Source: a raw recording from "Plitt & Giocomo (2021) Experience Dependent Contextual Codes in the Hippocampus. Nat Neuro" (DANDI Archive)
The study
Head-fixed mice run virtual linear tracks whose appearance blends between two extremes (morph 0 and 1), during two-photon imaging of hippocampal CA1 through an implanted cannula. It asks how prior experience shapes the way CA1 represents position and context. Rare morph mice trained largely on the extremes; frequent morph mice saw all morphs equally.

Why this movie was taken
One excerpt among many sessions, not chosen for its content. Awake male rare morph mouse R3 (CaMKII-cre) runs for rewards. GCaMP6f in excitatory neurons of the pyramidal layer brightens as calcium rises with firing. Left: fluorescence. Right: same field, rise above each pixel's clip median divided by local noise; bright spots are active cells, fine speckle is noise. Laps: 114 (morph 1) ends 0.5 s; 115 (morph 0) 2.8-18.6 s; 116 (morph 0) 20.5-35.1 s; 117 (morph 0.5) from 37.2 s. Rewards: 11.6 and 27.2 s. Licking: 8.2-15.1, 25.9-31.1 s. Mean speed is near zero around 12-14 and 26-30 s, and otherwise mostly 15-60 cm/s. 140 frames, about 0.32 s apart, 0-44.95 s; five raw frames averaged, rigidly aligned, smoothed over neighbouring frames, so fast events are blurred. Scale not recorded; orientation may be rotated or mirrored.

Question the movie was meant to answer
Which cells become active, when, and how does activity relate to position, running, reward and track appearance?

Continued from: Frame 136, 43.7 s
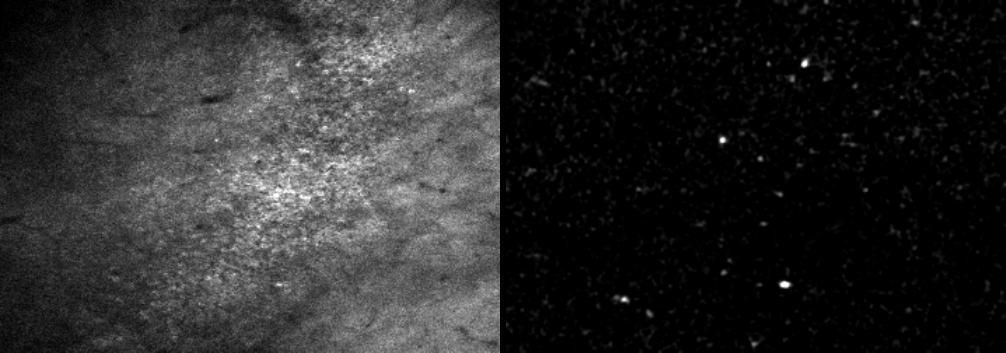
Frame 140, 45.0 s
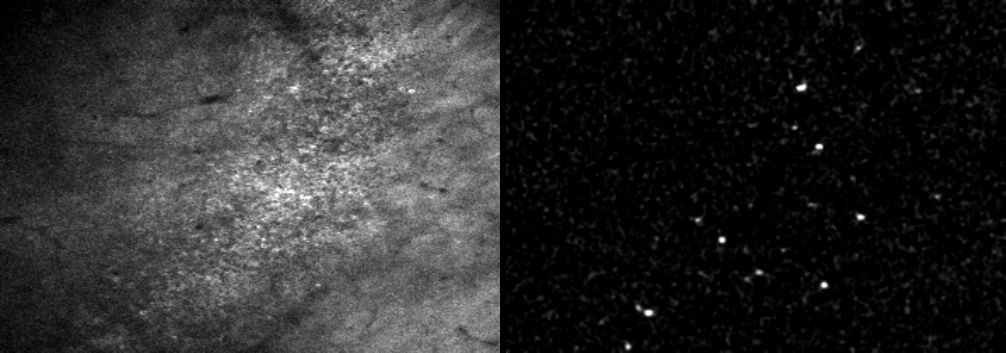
CA1 swaps most of its active cells again as the morph 0.5 run continues, ending with a moderately large, scattered group. The bright flank-side cell weakens at 44.0 s and is lost by 44.3 s, along with the two upper cells. Meanwhile a lower-end cell is strong from 44.0 s, and a central cell and a flank-side cell go from faint to bright by 44.3 s. These hold to the end, while an upper-end cell emerges at 44.6 s and by 45.0 s stands out even in raw fluorescence, probably from repeated spiking.

The handover fits advancing place fields. The losses by 44.3 s follow the same steep fall seen when other cells stop firing, and sharpness is unchanged, so no focal shift is needed. The mouse is at 240 cm by 44 s, about where licking began on lap 116, yet no licking or reward is recorded.

The clip ends mid-lap with a population that differs from the one seen on both morph 0 laps. Telling a morph 1 map from a separate or mixed one needs morph 1 laps, with identified cells aligned to position over many laps.

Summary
CA1 pyramidal cells fire sparsely, because excitation from CA3 and entorhinal cortex generally meets strong inhibition. Here a few cells to over a dozen were clearly active at most moments, in a changing, scattered set. During running, cells handed over within about a second (2.9-8.7, 15-20.7, 32-36 s), as staggered GCaMP6f rises and fades. Firing continued in the gaps between laps, with no track.

The sequence was not random. The two morph 0 laps recruited many of the same cells in the same order: 13 of 42 cells from the first 245 cm of lap 115 fired again on lap 116 at the same spot and position (0.3 expected by chance), and cells at the lap ends and in the gaps also recurred. On the morph 0.5 lap this sequence was absent and overlap fell to chance. That lap also had the largest active group, at 38.8-39.8 s, during slow running.

On both morph 0 laps the layer fell nearly silent around reward and the stop, apart from single cells, and recruited cells again as running resumed (15, 32 s). Running probably restores theta-paced drive. Image sharpness stayed nearly constant, so focus does not explain these changes.

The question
The movie answers this in good part. Few cells are active at once, they turn over during running, and activity drops at both reward stops and recovers with movement. Licking is not enough to sustain firing. Repetition across two morph 0 laps supports place coding, although position and elapsed time advanced similarly on them. Cells active just before reward did not repeat, so no fixed reward or licking group is visible.

Track appearance matters here: the morph 0.5 lap did not use the morph 0 sequence, by position or by time. Whether it resembles morph 1 cannot be judged, as there is only 0.5 s of morph 1 running, and one lap cannot separate remapping from lap-to-lap variability.

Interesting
1. The morph 0.5 lap recruits different cells from both morph 0 laps. I am fairly sure of the difference, unsure of its meaning. In another session from this mouse, two morph 0.5 laps did repeat each other (12 of 38 cells) and partly overlapped a morph 0 lap (5-7 cells), so intermediate tracks can have a reliable sequence. Test: compare many laps of each morph.

2. Cells fire in the gaps, partly in a repeated order, and some cross a lap boundary (20.7, 34.9-36.2 s). CA1 may carry self-motion, elapsed time or expectation when the scene is absent. I am fairly sure of the firing, unsure of its cause. Test: vary gap duration and running independently.

3. A start-of-track cell near the upper edge fires on both morph 0 laps (2.9, 20.7 s) and is silent at the morph 0.5 start, where a different nearby cell fires. It may signal context as well as position. Confidence is moderate for the match, low for the meaning. Near neighbours often replace one another, but known CA1 place fields show no order by location in the tissue (PMC12933062), so this may be chance in a dense layer. Test: track identified cells across many starts and all morphs.

